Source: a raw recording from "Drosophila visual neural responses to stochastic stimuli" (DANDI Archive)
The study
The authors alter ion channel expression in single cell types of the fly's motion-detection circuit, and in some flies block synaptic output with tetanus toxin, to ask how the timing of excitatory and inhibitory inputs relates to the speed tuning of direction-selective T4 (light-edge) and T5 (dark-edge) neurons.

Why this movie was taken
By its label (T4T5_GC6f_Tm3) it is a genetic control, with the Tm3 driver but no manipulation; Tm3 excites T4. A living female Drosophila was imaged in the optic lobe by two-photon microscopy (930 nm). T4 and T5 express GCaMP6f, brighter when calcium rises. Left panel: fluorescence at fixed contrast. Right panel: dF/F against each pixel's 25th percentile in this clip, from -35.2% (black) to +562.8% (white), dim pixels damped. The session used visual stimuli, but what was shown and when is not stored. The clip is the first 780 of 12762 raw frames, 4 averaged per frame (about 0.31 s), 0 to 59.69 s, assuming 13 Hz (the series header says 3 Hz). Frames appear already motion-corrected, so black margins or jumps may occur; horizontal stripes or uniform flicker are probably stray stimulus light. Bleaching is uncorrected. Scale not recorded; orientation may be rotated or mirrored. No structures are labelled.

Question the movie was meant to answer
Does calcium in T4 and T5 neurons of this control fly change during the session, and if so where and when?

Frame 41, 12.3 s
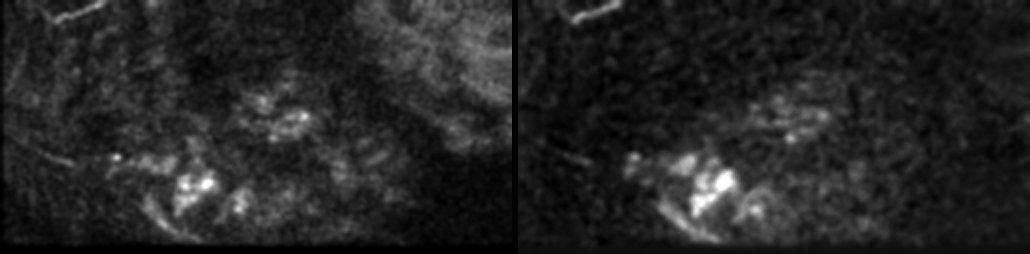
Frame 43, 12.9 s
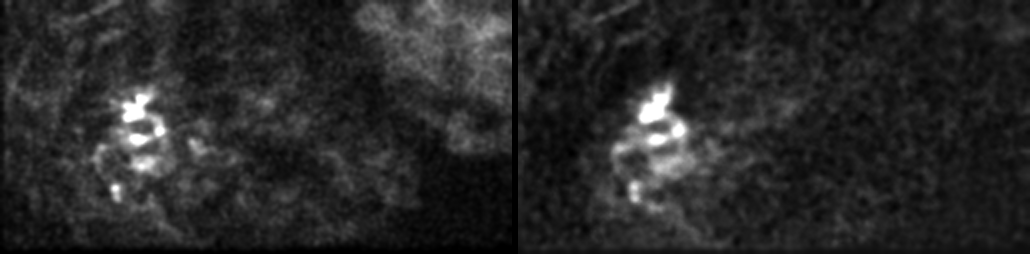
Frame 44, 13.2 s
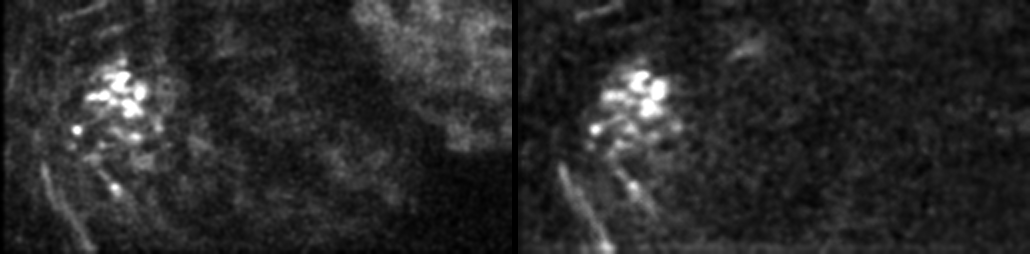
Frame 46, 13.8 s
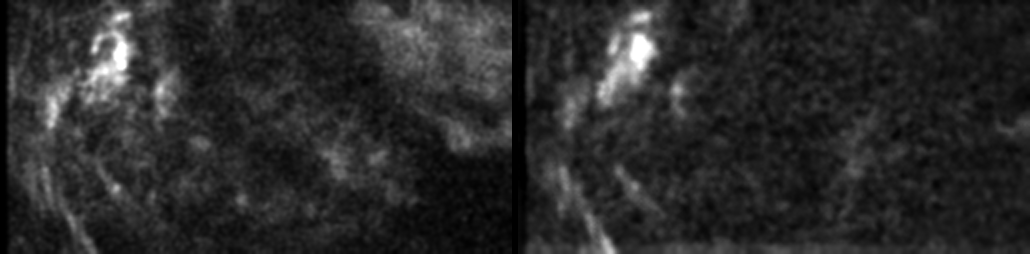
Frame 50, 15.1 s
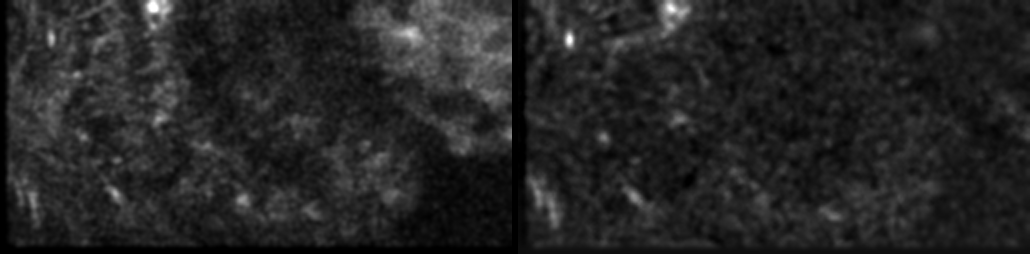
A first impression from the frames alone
Early light-rise response uses terminals of the opposite-direction track. Seen: the oblique band and zigzag terminal respond at about 9-10 s and again at 57.8-59.1 s, just before the lower-margin terminals open a sweep toward the outer side. The zigzag position closely matches where the oppositely directed sweep passes at 33.8-34.2 s, and sites there are also raised at 51.1 s. Inference: these terminals probably belong to the layer tuned to the opposite direction, yet they respond out of place and before the sweep. No matching response is seen at 21-23 s, when stray light falls before the same sweep direction, so it may be specific to brightening. A second stimulus element, a response to brightness onset, or cells with distant receptive fields are all possible. The notes leave this response unexplained.

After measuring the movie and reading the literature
Local early response before a light edge arrives
In one control fly, a small patch of motion-detecting nerve fibres lights up about 2.5 seconds before a bright edge appears to reach the part of the view it watches, in both cycles seen, but none of the four other flies that could be compared shows it clearly, and the cause, perhaps a reflection, is untested.

T4 and T5 terminals form ordered maps of visual space, so a moving edge sends a wave of calcium along them. Stray light rises and falls in six-second ramps beginning near 8, 20, 32 and 44 s. This suggests a light edge one way, a dark edge the same way, then the same pair the other way. That is inferred, because no stimulus log is stored.

The reader's event is real, in 2 of 2 cycles of this one movie. With regions drawn from the first cycle alone, the zigzag rises by 150% and then 169%, and the band by 100% and then 161%, against quiet noise of about 10%; plain fluorescence shows it too. The image hardly moved. Nothing happens at 20-23 s, as claimed.

The proposed identity holds only in part. Zigzag beads coincide with those lit by the opposite sweep at about 34 s, but they also match a frame after the same-direction sweep. Only the top of the band follows the opposite sweep; its larger lower part prefers the same-direction one. Most of the opposite track stays quiet in cycle 1, although more of it joins in cycle 2.

Zigzag and band share a position in visual space: their pixels are crossed at nearly the same moment. Compared with shifted masks this is only suggestive (p = 0.18 by one measure). The early event comes about 2.5 s before the inferred edge reaches that position.

The cause is untested. A fixed glint or reflection seen against a dark background is my preferred reading, at about 40%. A related protocol uses three surrounding screens, and silence when the local display is already bright fits. Against it, nothing moves as a full mirror image should, and the predicted dark counterpart is weak and elsewhere. A patchy response to increasing light, vertical-layer cells, chance activity and input from the other eye all remain.

None of the 4 evaluable other movies has a clear repeated equivalent: the best repeated patch is 3.8-10.1 SD, close to its control windows at 3.8-8.7, against 28.6 here. Strong early signals do occur in the first cycle only in the Mi4-TNT and Mi1-control movies, and planes are unmatched. The fifth has almost no sweep response.

The nearest paper opened finds that control T4/T5 hardly respond to full-field flashes, so a uniform luminance response is unlikely. The source paper could not be opened. More cycles would test stimulus locking; the log and receptive-field mapping would test the cause.

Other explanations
1. Opposite-direction terminals responding out of place (the reader's idea), about 12%. For: zigzag beads coincide with that track; cycle 2 includes a few more of its rows. Against: most of the band does not, rows at 33.23, 33.54 and 34.46 s reach only 18-22% in cycle 1, and zigzag sites also respond in other sweeps.
2. Uneven non-directional response to increasing light, about 18%. For: follows the dark-to-light ramp; band reaches 85% at 0.3 s when the clip starts. Against: absent in the first second of the second ramp, most of the map silent, and published controls hardly respond to full-field flashes.
3. Another stimulus element, or vertical-layer cells in this plane, about 13%. Against: not clear in two Tm3 controls, but planes differ.
4. Input from the other eye, or a labelled non-T4/T5 cell, about 7%. Fits the inferred edge position; untestable here.
5. Spontaneous or behaviour-linked activity, about 8%. For: this fly has other patchy events and some do not repeat. Against: the same map returns 48 s later, but that is only one repeat.
6. Motion, focus, saturation or baseline artefact: about 2%.

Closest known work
Nearest opened: PMC13211874. Control T4 and T5 hardly respond to full-field ON/OFF flashes; blocking C2 or C3 makes T4 of all four layers respond to light onset. Same: GCaMP6f at T4/T5 terminals. Differs: ours is a local event in one unmanipulated fly during a slow ramp. What is left as new is that one event, of unknown cause.
PMC5047565 (opened): topographic map of T4/T5 terminals for grating directions, with selective and non-selective regions; no pre-edge event in the passages read.
PMC10522332 (opened): related protocol, 930 nm, 6-13 Hz, three back-projection screens over 270 degrees, ROIs typed by light and dark edges. Used for likely geometry only; no such event in the passages read.
PMC5582866 (not opened; search result only): direction tuning of all T4/T5 subtypes.

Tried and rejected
- Travelling mirror-image edge: no propagation; frames 33-37 match mainly frames 111-112.
- Band on the opposite track: weak bead match.
- One-position clustering against translated masks: 4.6th percentile for spread, p = 0.18 for fraction; not conclusive.
- Dark counterpart near 48.3 s: weak and differently placed.
- Projection, averaging and excerpting: 4-frame averaging (0.31 s) blurs timing but cannot create an event lasting 1-2 s. The 25th-percentile baseline sets the percentages, but the left panel shows the same rise. One optical plane can mix terminals of different layers, which limits identity. The 60 s excerpt allows only two cycles.
- Motion and saturation: negligible.
- Searches for binocular T4/T5 input and display reflections found nothing specific.

